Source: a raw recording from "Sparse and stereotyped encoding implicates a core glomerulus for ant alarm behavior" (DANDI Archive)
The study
The authors image odour-evoked calcium signals in the antennal lobe, the first smell centre, of living clonal raider ants (Ooceraea biroi), giving alarm pheromones, general odorants or paraffin oil (negative control). They ask how alarm pheromones are represented across glomeruli and how alike this is between individuals.

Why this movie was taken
One of many trials in the unilateral alarm pheromone set (13 ants); not chosen for what it shows, so it may be uneventful. A transgenic worker, 98-104 days into adulthood, expresses GCaMP6s in olfactory sensory neurons (ObirOrco-QF2, 15xQUAS-GCaMP6s); their axons brighten as calcium rises. Right antennal lobe, two-photon; up is lateral, right is anterior (display may be rotated or mirrored). The odour is given from 2.3 to 7.3 s. Left panel: fluorescence, dim planes brightened. Right panel: largest rise among planes over the first two volumes, black 0% or less to white +209%; falls are not shown. Maximum projection of 8 of 33 planes (35-140 µm deep, 15 µm apart), so depth is lost. 40 volumes, about 1.2 s apart, 0 to 47.18 s; 0.385 µm per pixel. Sideways shifts were corrected plane by plane; remaining movement or depth drift can cause speckle, patches or bright edges at right. Bleaching is uncorrected.

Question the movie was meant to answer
Does fluorescence in the antennal lobe change around the odour presentation, and if so where, when and for how long?

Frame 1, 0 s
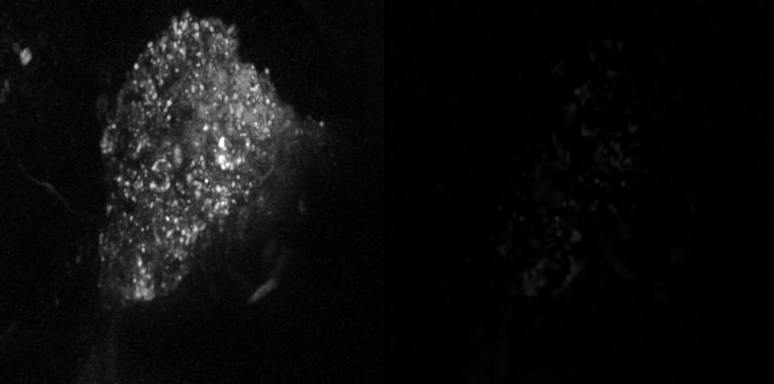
The antennal lobe is at rest, before odour arrives, and its sensory axons already carry visible GCaMP6s. These axons come from olfactory neurons in the antenna. In insects generally, each neuron uses mainly one odorant receptor, which works with the co-receptor Orco as an odour-gated cation channel. Neurons sharing a receptor usually converge on one glomerulus, where they excite projection neurons and local interneurons; clonal raider ants have about 500 glomeruli. When an odorant opens the receptors, spikes reach the terminals and voltage-gated channels admit calcium, which GCaMP6s reports. Because only sensory neurons carry it, the movie reads the lobe's input, not its output.

Here the labelled axons fill a compact lobe with bright puncta and a few ring-like outlines, probably clustered terminals and glomerular rims, though stacked planes blur their borders. Resting brightness mixes indicator amount with calcium, so the brightest spots need not be the most active axons. The map of rises is nearly black, as it must be in a volume that helps define baseline; its faint flecks probably reflect noise or slight movement. From 2.3 s, 4-methyl-3-hexanol will test whether few glomeruli respond or many.

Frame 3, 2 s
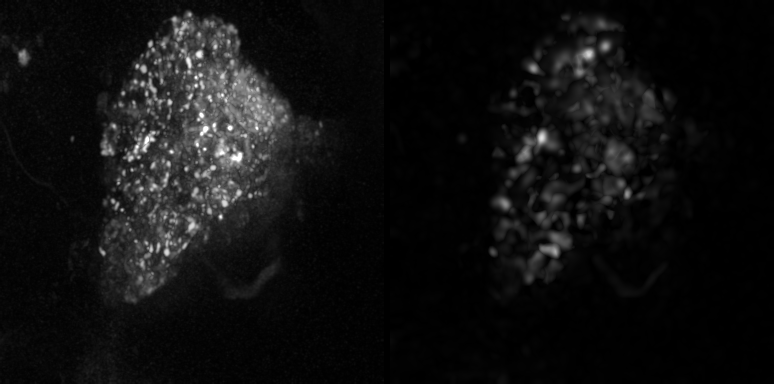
The brain keeps moving as the odour valve opens, so a calcium response cannot yet be separated from tissue displacement. This third volume begins around 2.4 s, barely after onset. Resting structure already changed between 0 and 1 s, when the curved strand beyond the lobe's edge altered form and ring outlines appeared or faded, so the movement predates the odour and need not be a reaction to it. The sensory axons now show patchy apparent rises across much of the lobe, but their resting puncta and ring outlines have rearranged again and the thin process outside the lobe has shifted. Calcium entry would brighten terminals in place. Movement in depth instead carries different terminals into each plane, probably driven by muscle contraction or haemolymph pulses in the living ant.

One rounded, roughly glomerulus-like patch near the lobe's centre was faintly up at 1 s and is now stronger. Its start before the odour argues against a purely evoked rise, though an early response could be adding to it, since later-scanned planes may catch it. A real response should hold its position, outlast this shift and then decay.

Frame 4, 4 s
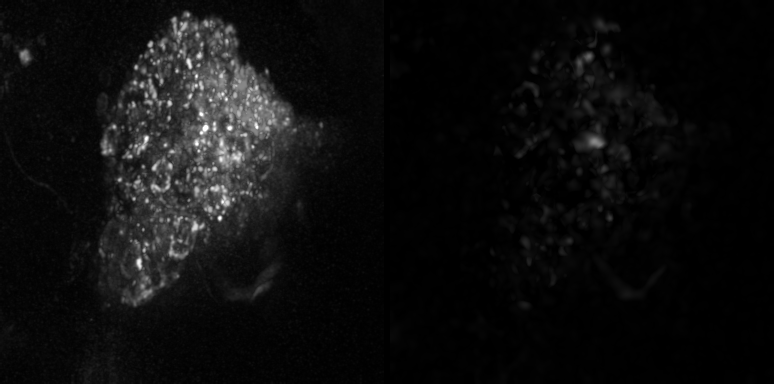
The lobe has largely settled back toward its resting position, and one compact spot of sensory input now stands out as a possible odour response, a little over a second into the 4-methyl-3-hexanol pulse. Most of the scattered rises have faded and the ring-like outlines have reappeared. Such widespread loss within one volume favours movement over calcium, because many driven receptor types should not fall silent together.

The new patch, near the lobe's centre and about the size expected of a glomerulus, was not prominent at 2 s. Axons sharing one receptor may be firing together and admitting calcium into their terminals there. Its onset falls within the nominal pulse, but another ant in this dataset, given a stronger dose, shows clear input only about 5 s after the valve opens. The spot would therefore be unusually early, and spontaneous firing or leftover displacement could also produce it, so it must persist in place.

The rounded patch noted earlier lies just beside it and has dimmed to a faint glow, which weakens the case that it was an evoked response. So far the input looks sparse rather than lobe-wide.

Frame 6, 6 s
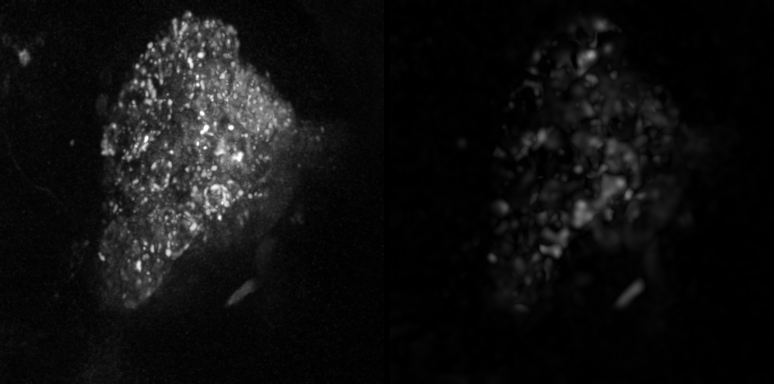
The brain is moving again while 4-methyl-3-hexanol is still flowing, so most of the new rises cannot be read as calcium entering sensory terminals. Small scattered rises appear across the lobe at 5 s and have largely given way to a different pattern by 6 s. Meanwhile the curved strand outside the lobe shrinks to a short rod, the thin process fades, and ring-like outlines near the lobe's margin change form, as expected if tissue shifts in depth.

The candidate spot near the lobe's centre keeps its place but falls by about a third by 5 s and then changes little. Adaptation of the sensory neurons could do this, but so could those axons slipping partly out of the sampled plane, so the case for a response is now weaker.

Broader, glomerulus-sized patches have risen by 6 s along the margin facing the strand. Odour-driven input there is possible, but this is also where the anatomy changed most.

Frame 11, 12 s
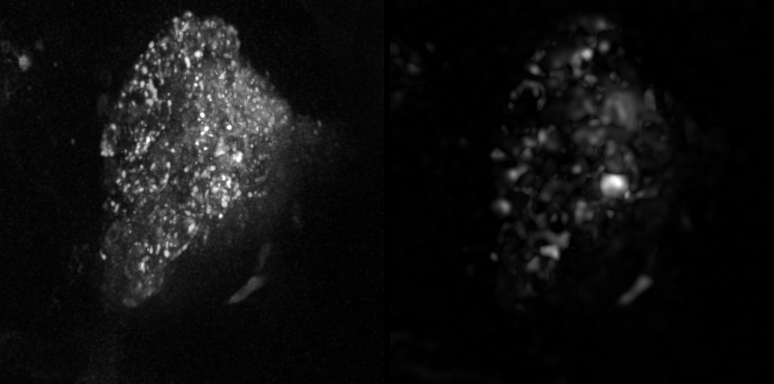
One group of sensory axons now gives the strongest candidate odour response, in a single compact patch about 10 by 7 µm along the margin facing the strand. It was weak at 6 s, grows through the volumes starting at 7 and 8 s, peaks near 10 s at a mean rise of at least 180% and remains strong at 12 s. From 6 to 7 s it brightens while the surrounding anatomy hardly changes. At 8 and 10 s the rest of the lobe matches its resting state about as well as at 5 s, when the patch was absent, so displacement explains it poorly.

Calcium probably accumulated in terminals sharing one receptor. Less than half of the rise precedes the valve's closing at 7.3 s, and part of the 6 s signal may be movement. Slow odour delivery is the simplest reason, because in another ant of this dataset the main rise to the same odour, at a higher dose, also appears near 7 s and peaks near 10 s. Slow GCaMP6s decay adds some persistence, and an off-response is less likely but not excluded.

A broader, fainter patch nearer the lobe's hazier side appears at 8 s and also persists, perhaps weaker input to another glomerulus. A neighbouring margin patch fades and partly returns, and the scattered flecks keep rearranging, so those remain doubtful.

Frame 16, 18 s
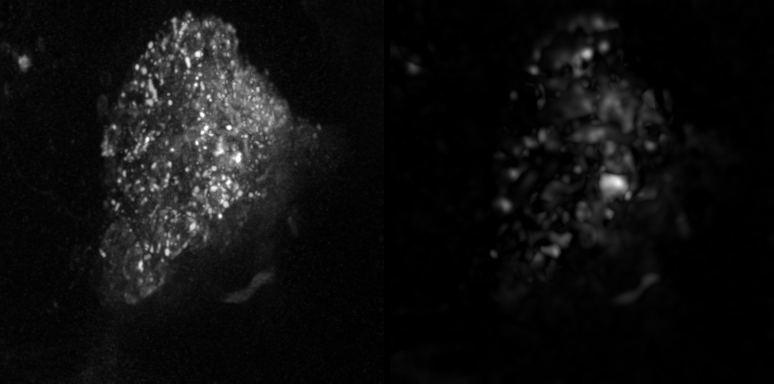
The sensory axons in the margin patch still appear strongly loaded with calcium almost 11 s after the valve closed. The patch holds its place and outline, declining only from about 160% to 145% since 12 s, while the strand outside the lobe keeps switching between rod, bent and curved forms. Its lower edge briefly grows a tail at 16 s, which is probably movement rather than input spreading to a neighbour.

GCaMP6s usually decays within a few seconds of calcium clearing, so slow indicator alone is an unlikely explanation. Odour arriving late and lingering in the airstream or antenna, or prolonged receptor neuron firing, would keep calcium entering. Another ant in this dataset, given more of the same odour, likewise takes about 10 s to lose half its peak. A lasting depth shift is unlikely to be the main cause, because at 15 s the lobe lies about as near its resting state as at 5 s, before the patch existed.

The broader, fainter patch also persists, with a weak band beside it, so modest input to other glomeruli remains possible. It grows most when the lobe is most displaced, which keeps it insecure. By contrast, several scattered flecks fade by about 15 s and reappear in similar places by 17 s, suggesting tissue returning to an earlier position rather than renewed activity.

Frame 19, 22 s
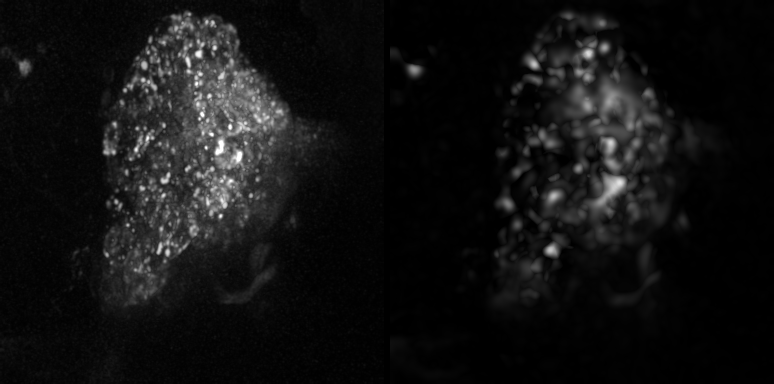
The calcium signal in the margin patch may be starting to fall, about 14 s after the valve closed, but the brain moves again before this can be confirmed. The patch is little changed at 19 s, then smaller and dimmer at 21 s, as expected if its receptor neurons fire less and terminals pump calcium out. At 22 s it stretches into a tailed shape resembling the one at 16 s, while speckled rises spread across the lobe and the strand outside it changes from rod to hooked curve. That combination favours a depth shift over renewed firing or recruitment of neighbouring glomeruli, so the 21 s dimming could be displacement too.

The broad, faint rise nearer the hazier side persists through all these volumes and looks stronger at 22 s. Lingering weak input fits its stability, but the extra brightness arrives with the movement and should not count as a second response. No new odour-driven glomerulus can be identified here.

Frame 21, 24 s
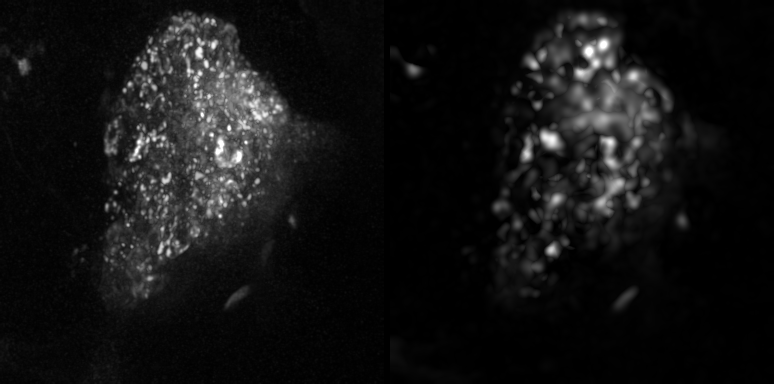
The candidate calcium response in the margin patch probably is decaying, about 17 s after the valve closed, although movement still blurs the evidence. The patch dims by about a fifth between 22 and 24 s and is now well below its level at 12 s. What looked like its tail becomes a slanting bar whose bright end lies nearly 10 µm from the patch centre at 23 s, then weakens as the strand outside the lobe changes from hook to short rod. The bar is therefore probably a neighbouring structure carried into the plane, while the dimming of the patch itself hints at receptor neurons firing less and terminals clearing calcium.

A compact, roughly glomerulus-sized rise appears abruptly at 24 s on the opposite side of the lobe. It arrives with the strand's change and a clearer ring-like outline near the lobe's centre, so different terminals have probably entered the plane. A similar rise, with a similar bar, appears in a trial of this ant with 4-methyl-3-heptanol, which further favours displacement. Two small spots toward the tip farthest from the strand strengthen from 22 s, before that switch, but look more like individual puncta than a whole glomerulus. The broad, faint rise persists.

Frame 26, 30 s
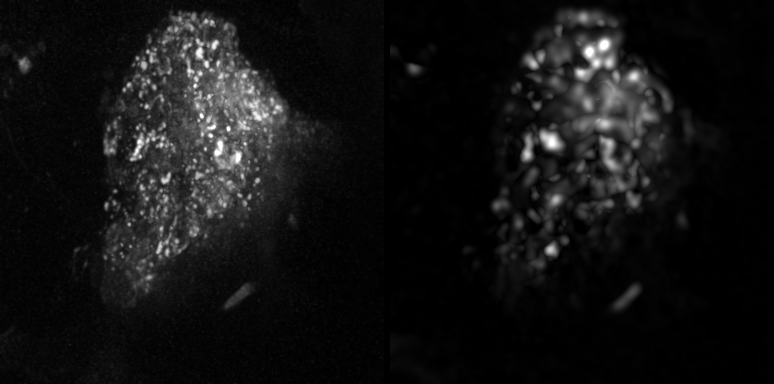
The margin patch has lost most of its apparent calcium by 30 s, declining fairly steadily from its earlier peak, with a slanting bar flickering beside it. The bar is there at 24 to 27 s, fades at 28 s, returns at 29 s and is mostly gone again at 30 s. GCaMP6s in terminals clearing calcium should not alternate like this, and the bar lies mainly outside the patch's earlier outline, so it is probably other tissue moving through the plane as the strand outside the lobe keeps changing form. A trial of this ant with 4-methyl-3-heptanol shows a similar bar when the lobe is displaced. Input to the patch has probably declined, though with the lobe so far from rest its time course cannot be read precisely.

The compact rise opposite persists in place throughout, meeting the test of persistence. That test is too weak: its abrupt start about 17 s after the valve closed and its flat level since fit a lasting depth shift better than receptor-driven firing. The two spots toward the tip hold equally steady. The broad, faint rise also persists, but the band beside it breaks up at 25 and 29 s, so it is less convincing as input.

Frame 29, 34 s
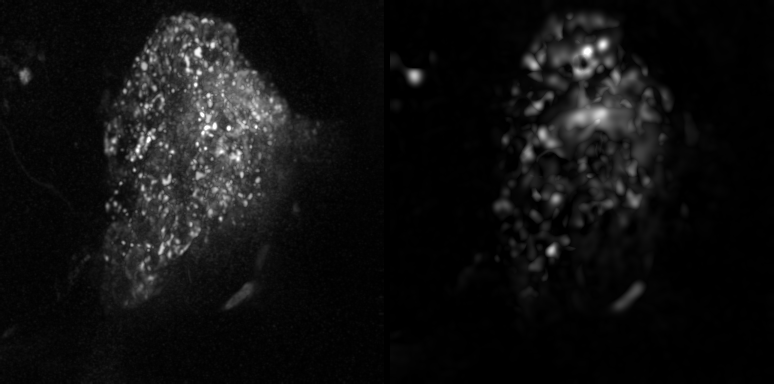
The brain shifts in depth again, and this weakens the case for calcium responses in several glomeruli. Beside the margin patch the slanting bar returns at 31 s and brightens by 33 s, about 25 s after the valve closed, then nearly vanishes at 34 s. It is present while the strand outside the lobe is curved and lost when the strand is a rod, so terminals are probably passing through the sampled plane. The bar's brightest end lies nearly 10 µm from the patch's earlier centre, so its return does not mean that odour-driven input resumed; the patch itself stays at less than half its peak before dimming further at 34 s. Spontaneous firing in the bar cannot be excluded.

The compact rise opposite largely collapses between 33 and 34 s, just as the ring-like outline near the lobe's centre disappears and the thin process outside reappears. That supports displacement over prolonged receptor-driven input. The broad, faint rise also breaks up then, while the neighbouring band widens and brightens, so neither now reads securely as odour input. The two tip spots stay bright, which shows only that the shift affects depths and regions unequally.

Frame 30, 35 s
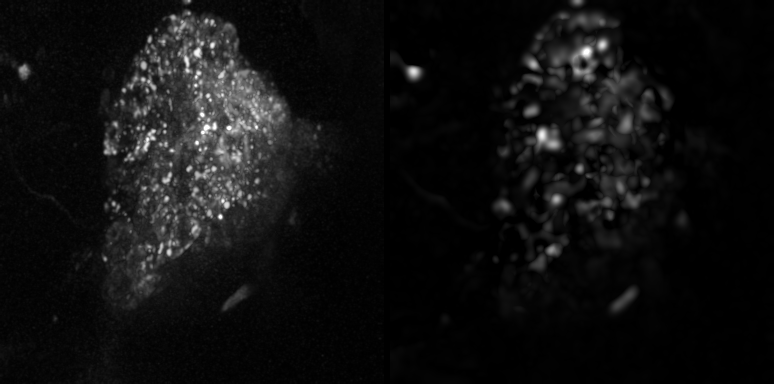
The brain is still shifting in depth about 28 s after the valve closed, and no odour-driven input can be singled out. The band that widened and brightened across the lobe at 34 s breaks into small fragments one volume later. Calcium clearance reported by GCaMP6s could dim terminals that quickly, but should leave a fainter version of the same shape. Fragmentation instead suggests that the band was mainly displaced tissue, and the broad, faint rise beside it does not recover as a coherent patch.

A compact, two-part rise brightens abruptly on the side where the opposite patch collapsed at 34 s. It is probably the same terminals returning to the sampled plane, though a brief burst of firing is not excluded. The process outside the lobe also changes course and becomes clearer, supporting movement.

The margin patch stays nearly absent while the strand remains a rod, matching their recent pairing. The two tip spots hold steady, so this shift again affects regions unequally.

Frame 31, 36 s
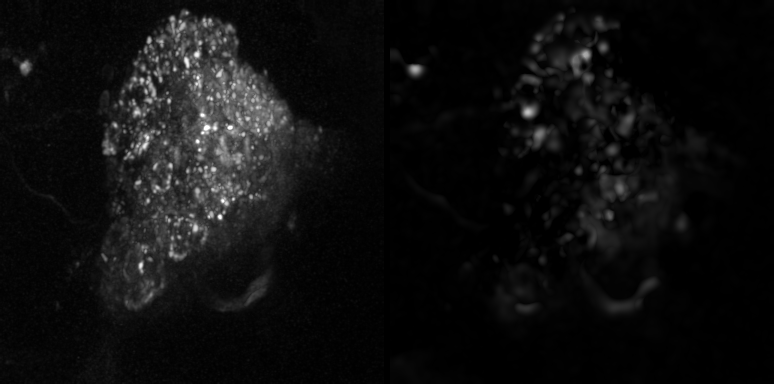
The lobe has probably moved part of the way back toward its resting depth about 29 s after the valve closed, making this volume more informative than the last few. The strand outside the lobe lengthens from a rod to a hook and clear ring-like outlines, probably glomerular rims, reappear, while many scattered rises dim together. Sensory terminals with different receptors would be unlikely to clear calcium so synchronously within about a second, so most of those rises were probably displaced tissue.

A faint, rounded glow lies where the margin patch was, at about a quarter of its peak, although the strand is curved again, so the pairing of patch and strand is not strict. The weak glow could be the last of the calcium or residual displacement; either way it modestly favours input to this glomerulus having subsided.

The two tip spots finally weaken, and the two-part rise dims while a neighbouring compact spot brightens. That exchange looks more like shifting terminals than a new response, as does the faint arc along one rim.

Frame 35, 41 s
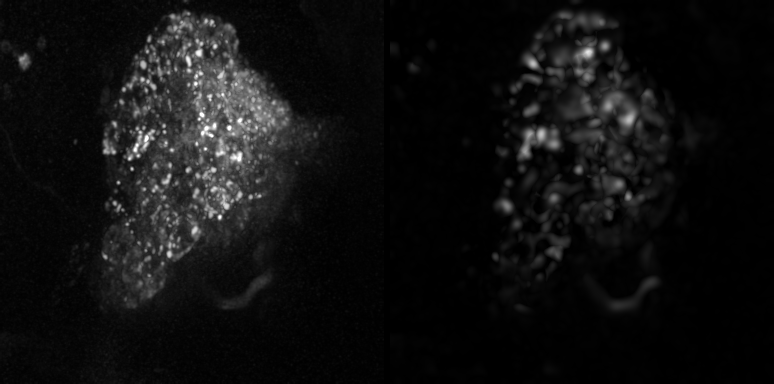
The lobe passes close to its baseline state at 38 s, about 30 s after the valve closed, then moves away again. At 38 s nearly all apparent rises vanish, including the broad, faint one, and no patch remains along the margin facing the strand. Around that site the lobe matches its resting state even better than at 8 to 15 s, when the patch was strong. Prolonged calcium in those terminals should have survived a return to the resting plane, so any odour-driven input has most likely ended by now.

From 39 s to 41 s, rises build across most of the lobe while the strand outside becomes curved again, the thin process fades and rim outlines rearrange. That is probably slow depth drift rather than synchronous firing of many receptor types. An arc along one glomerulus-sized rim grows in place through these volumes. Terminals clustered at a rim could fire spontaneously, but its timing with the drift favours displacement.

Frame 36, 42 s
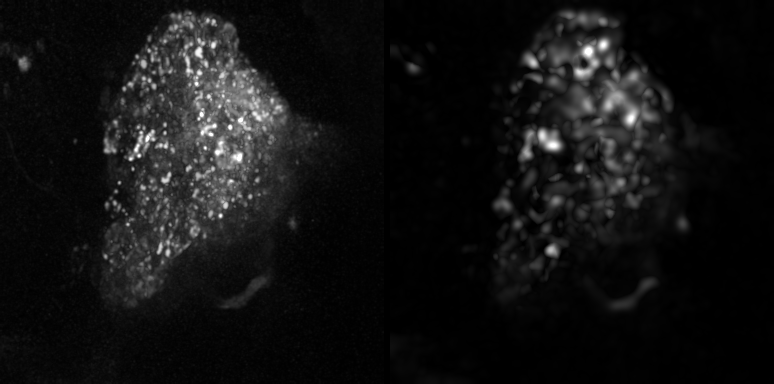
The lobe is probably still drifting away from its baseline depth about 35 s after the valve closed, with no new odour-driven input that can be identified. Rises already present at 41 s strengthen nearly in place: the rim arc, a ring of spots around a dark core, and a cluster among bright resting puncta on the side opposite the arc. Such stability would suit calcium building in terminals, but these groups brighten together while a ring-like outline near the margin facing the strand disappears and an isolated spot appears outside the lobe in both panels. Displacement explains that combination better than several receptor types firing together so late.

The strand stays curved with little change, so it does not track the shift everywhere. A small spot brightens along the margin facing it, but it is more compact than the earlier patch and is not evidence of a renewed response there.

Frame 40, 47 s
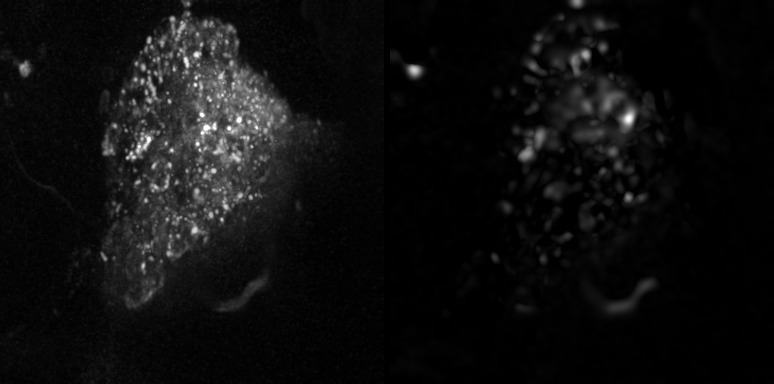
The lobe stays displaced but nearly steady until 46 s, then shifts sharply in depth at 47 s, almost 40 s after the valve closed. Most bright groups hold through 46 s, so the drift I described at 42 s had largely paused. At 45 s an elongated rise appears near the margin facing the strand, just as the strand becomes a faint V, and disappears at 47 s when the strand is hooked again. It has the place and slant of the bar seen around 23 to 33 s, so terminals moving through the plane explain it better than renewed odour input.

At 47 s most rises fall together, while the thin process reappears and a rounded body outside the lobe brightens. One compact spot and the faint glow around it, toward the hazier side, survive. Spontaneous firing is possible, but this area was dark at 38 s, so it is not input sustained since the odour.

The margin patch from about 7 to 19 s remains the one convincing candidate response to 4-methyl-3-hexanol. Its terminals brightened in place without a matching change in anatomy, but movement leaves its true duration unmeasured.

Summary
Odour-gated receptors excite antennal sensory neurons, whose spikes admit calcium into glomerular terminals, where GCaMP6s reports it. This movie therefore reads input to the lobe, not its output. The axons showed resting puncta and rim-like outlines, and the brain was already moving between 0 and 1 s, before the odour. At about 2 s apparent rises spread across the lobe while resting structures rearranged, favouring movement. A spot near the centre at 4 s weakened by 6 s. One compact patch, about 10 by 7 µm, along the margin facing the strand then rose sharply between 7 and 8 s, peaked near 10 s and stayed strong to about 19 s, probably through firing of neurons sharing a receptor. From 21 s, larger depth shifts blurred its decline and brought a separate slanting bar in and out of view beside it. At 38 s, near the baseline depth, almost all rises disappeared, so evoked input had probably ended. Later rises from 39 to 47 s mostly reflected displacement.

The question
The movie answers partly. Fluorescence changes around the odour, but only the margin patch is a convincing candidate for odour-driven input. It is faintly up at 6 s, perhaps partly through movement, grows from 7 to 8 s, reaches a mean rise of at least 180% near 10 s and holds its place through 19 s, with the 12 s frame showing it clearly. It is strong in volumes that match the resting anatomy no better than others where it is absent, so movement alone does not make it. Another trial of this ant with the same odour shows a weaker patch at the same site from about 8 s, also late. Broader, fainter input toward the hazier side, from 8 s, is less secure because it follows lobe-wide displacement. Both had gone at 38 s, though movement prevents measuring when they ended. Widespread rises at 24 s and from 39 to 46 s accompany changed anatomy; much of the 24 s pattern recurs in this ant's trial with 4-methyl-3-heptanol. Without a paraffin oil comparison the odour's causal role is likely but unproven, and weak or brief responses elsewhere could be hidden.

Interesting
1. The margin patch peaks near 10 s, after the valve closed at 7.3 s. Slow delivery is the likeliest reason: another ant given 48% of this odour also responds only from about 7 s, peaks near 10 s and takes about 10 s to fall by half, and a related study describes a built-in stimulus delay of 3 s (PMC11265976). Sustained firing could prolong the signal; an off-response is less likely. I am confident of the timing and moderately sure of the cause. Different pulse lengths and a photoionisation detector at the antenna would separate these.

2. Displacement produces repeatable false responses. The slanting bar and the compact rise on the opposite side come and go with anatomy, and similar shapes appear in this ant's trial with another odour. Movement also preceded the odour here, so this trial gives no good evidence that the ant was reacting to it. I am fairly confident. A calcium-insensitive reference fluorophore, and body video during odour, paraffin oil and no-puff trials, would test both points.

3. Sensory fluorescence forms ring-like outlines, clear at 36 s. Terminals may concentrate at glomerular rims, as they do in most honeybee glomeruli, where the core lacks sensory endings (PMC3807565). I am moderately confident, though projection could create some rings. High-resolution stacks with synaptic and projection-neuron labels would show it.

